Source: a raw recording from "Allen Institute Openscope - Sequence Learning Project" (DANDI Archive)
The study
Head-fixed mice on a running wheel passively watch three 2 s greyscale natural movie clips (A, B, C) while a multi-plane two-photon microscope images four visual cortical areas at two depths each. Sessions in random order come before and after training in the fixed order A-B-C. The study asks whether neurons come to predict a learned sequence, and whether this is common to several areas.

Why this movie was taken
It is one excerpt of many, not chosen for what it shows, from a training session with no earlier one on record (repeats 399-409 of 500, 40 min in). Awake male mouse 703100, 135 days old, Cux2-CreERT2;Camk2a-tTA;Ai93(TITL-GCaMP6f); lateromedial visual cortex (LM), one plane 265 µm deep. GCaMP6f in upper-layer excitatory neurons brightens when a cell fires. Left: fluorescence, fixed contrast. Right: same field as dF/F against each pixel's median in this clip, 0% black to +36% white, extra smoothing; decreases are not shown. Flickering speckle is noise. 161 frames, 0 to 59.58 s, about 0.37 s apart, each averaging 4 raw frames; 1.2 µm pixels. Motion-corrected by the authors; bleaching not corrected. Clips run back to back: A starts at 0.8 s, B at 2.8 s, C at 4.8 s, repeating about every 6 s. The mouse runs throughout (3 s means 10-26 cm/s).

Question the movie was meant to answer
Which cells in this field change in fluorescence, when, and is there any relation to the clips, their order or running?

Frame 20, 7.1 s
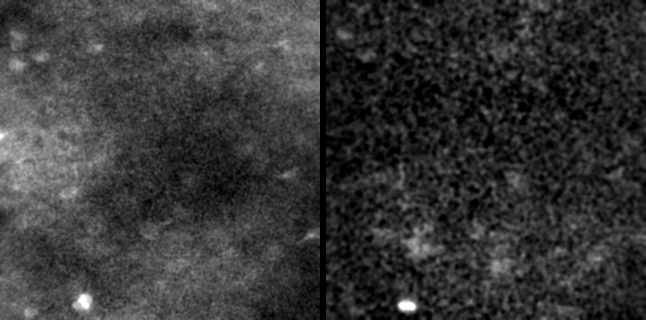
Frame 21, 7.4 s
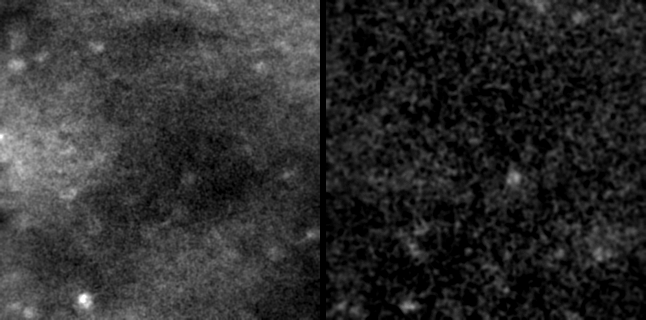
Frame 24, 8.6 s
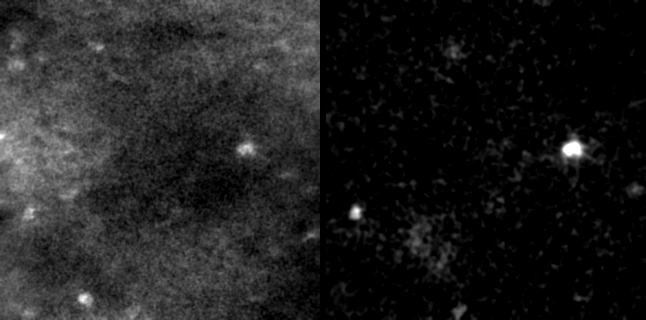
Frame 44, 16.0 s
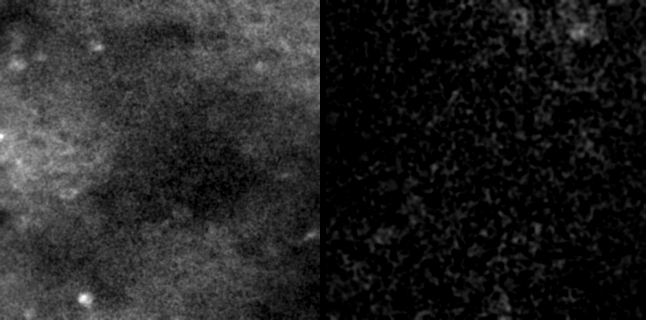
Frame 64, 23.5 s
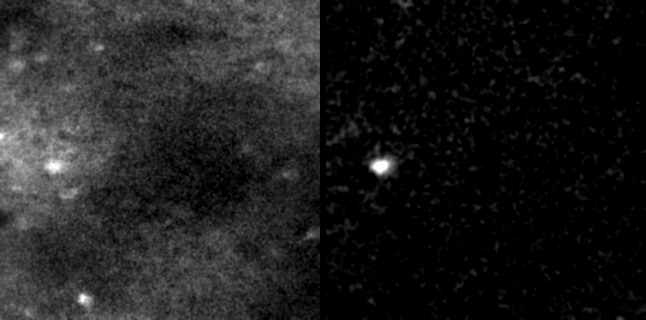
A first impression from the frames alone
A second, fainter cell may share the end-of-C and end-of-B timing. The frames show a faint soma at what looks like the same place at 6.7-7.1 s (C-to-A), weakly at 28.7 s (late B) and at 43.2 s (just after A's onset). The notes mention an upper left soma only at 43.2 s and do not link these times. At 6.7 and 28.7 s it is active with the neuron touching the brightest soma, most of the field away. At 43.2 s it is active while that neuron is silent, so the two are not one shared artefact. Inference: several cells here may carry an end-of-clip or clip-change signal.

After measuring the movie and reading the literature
Faint cell's link to clip changes is weak
One faint neuron in a mouse's visual cortex really did light up three times near changes between movie clips, but its link to the restart of the sequence rests on 4 of 20 restarts in two sessions, could be chance, and was not shared by the cells around it.

First, what is missing or negative. The test that would settle this, the cell's trace over all 500 repeats and the later random block of the same session, cannot be run on a 10-repeat excerpt. A search over every phase of the cycle finds no significant locking in either fixed-order movie (p 0.43 and 0.86). And the wider idea, that several cells signal clip ends, fails in 4 of 4 movies tested.

What is seen is a real faint soma. Its three flashes, at frames 19-20, 78 and 116-117, fall on one place within about 4 px and reach 8-14% (z 5-8). After removal of diffuse brightness two events stay clear (z 5.0-5.3), while the one at 28.7 s drops to 3.3, no better than an off-boundary flash at 11.5 s (3.1). The third event starts one frame earlier than described. With four raw frames averaged into each, all three first frames straddle a clip change, so late C cannot be told from early A. The cell is not a copy of the bright touching neuron, which is silent at 42.8-43.2 s.

The same soma was found in two later sessions by position, within about 1 px. In the fixed-order one, 2 of 10 A onsets carry an event, as in the main movie: 4 of 20 in all. With the window first used, p is 0.037 in the main movie and 0.06-0.11 in the second, joint 0.007. A narrower window gives 0.012 and 0.014, but I chose it after seeing both sessions. One large event carries the second session (p 0.19-0.22 without it). The cell is the best of 36 ROIs on the joint measure, and joint p 0.007 does not survive correction for 36.

In the random session it ignores 8 of 8 A onsets and 3 of 3 C-to-A changes, and fires about 1 s into B on 3 of 5 trials (corrected p 0.025). That speaks against a generic clip-change cell. It does not show dependence on order: a cell that answers 20% of restarts misses three in a row half the time.

The likeliest account, about 55%, is an ordinary sparse movie-responsive neuron; chance timing is next, about 35%. The nearest paper opened, PMC8397750, describes sparse, time-precise, gain-variable movie episodes in V1. PMC10849505 reports more responses near transitions after sequence training. Nothing shown here goes beyond a weak example in LM.

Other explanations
1) Chance timing of rare spontaneous events (about 35%). For: cycle-wide corrected p 0.43 and 0.86; the best of 36 ROIs is expected to look good, since joint p 0.007 times 36 is not significant. Against: the same boundary in two sessions.
2) Residual neuropil brightening at A onset (about 7%). For: the ring rises 2-6% at the main-movie events and the raw correlation with the whole field is 0.43. Against: soma-shaped peaks; events survive regression.
3) End-of-clip or clip-change signal in several cells, the first reader's inference (under 3%). Against: C and B onsets null in both fixed-order sessions; all onsets together null for this cell in main (p 0.14), 15660 (0.36) and random (0.84). Event peaks within 0.4 s of any change (chance 0.40): main 93 events in 40 ROIs 0.44, p 0.23; 15660 27 events in 13 ROIs 0.33 (p 0.65 without the bottom-left neurons); 15382 105 events in 41 ROIs 0.26, p 0.93; 15408 44 events in 33 ROIs 0.32, p 0.78. Positive control: the touching neuron in the main movie, C-to-A p 0.019, trial-to-trial r 0.435. It is a single-cell control; the population test itself had no positive control.
4) Learned, order-specific restart signal (about 5%, overlaps the best explanation). For: 4 of 20 against 0 of 3 C-to-A changes. Against: a 20% cell misses all three 51% of the time; Fisher p 1.0 (0 of 8 A onsets: 0.29).
5) Bleed-through from the touching neuron: excluded; about 245 px away and silent at F116/117.

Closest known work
Nearest: PMC8397750 (opened, passages): mouse V1 L2/3 neurons answer repeated natural movie clips with sparse episodes, precise in time but variable in gain over weeks. Same: rare transients near one movie time, days apart. Differs: V1, trial-averaged episodes. Nothing established here is new beyond one weak LM example.
PMC10849505 (opened, passages): after days of a four-grating sequence more V1 L2/3 cells peak at or near element onset or just before the next transition. Differs: V1, gratings, grey gaps, pre-training baseline, population statistics.
PMC10619982 (opened, passages): nearly all visual thalamo-cortical neurons have movie-fields. Differs: no clip training.
PMC8397766 (abstract only): natural-movie responses drift across sessions, which could explain the different moment in the random session.

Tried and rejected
An earlier version of this report called the -0.2 to +0.5 s window fixed beforehand; it was not, and the claim is withdrawn. Null: all clip changes (p 0.14); C onset alone (0.38); shared timing with the touching neuron (0.12); B+1 s in fixed-order sessions; cycle-wide search; population clustering in four movies. The plus or minus 0.75 s window is null in each session alone (0.11, 0.16), joint 0.027.
Artefacts: rigid motion at most 0.5 px and no saturation in the ROI. Axial motion was not measured. Averaging 4 raw frames and the unknown label convention (start or centre) blur timing by up to 0.37 s; they could not create the soma-shaped events but do prevent placing them before or after the cut. Display compression to 8 bits and the lack of bleaching correction would not make single-frame local peaks. A 10-repeat excerpt could produce apparent locking by chance. rec_16015156 was not opened.

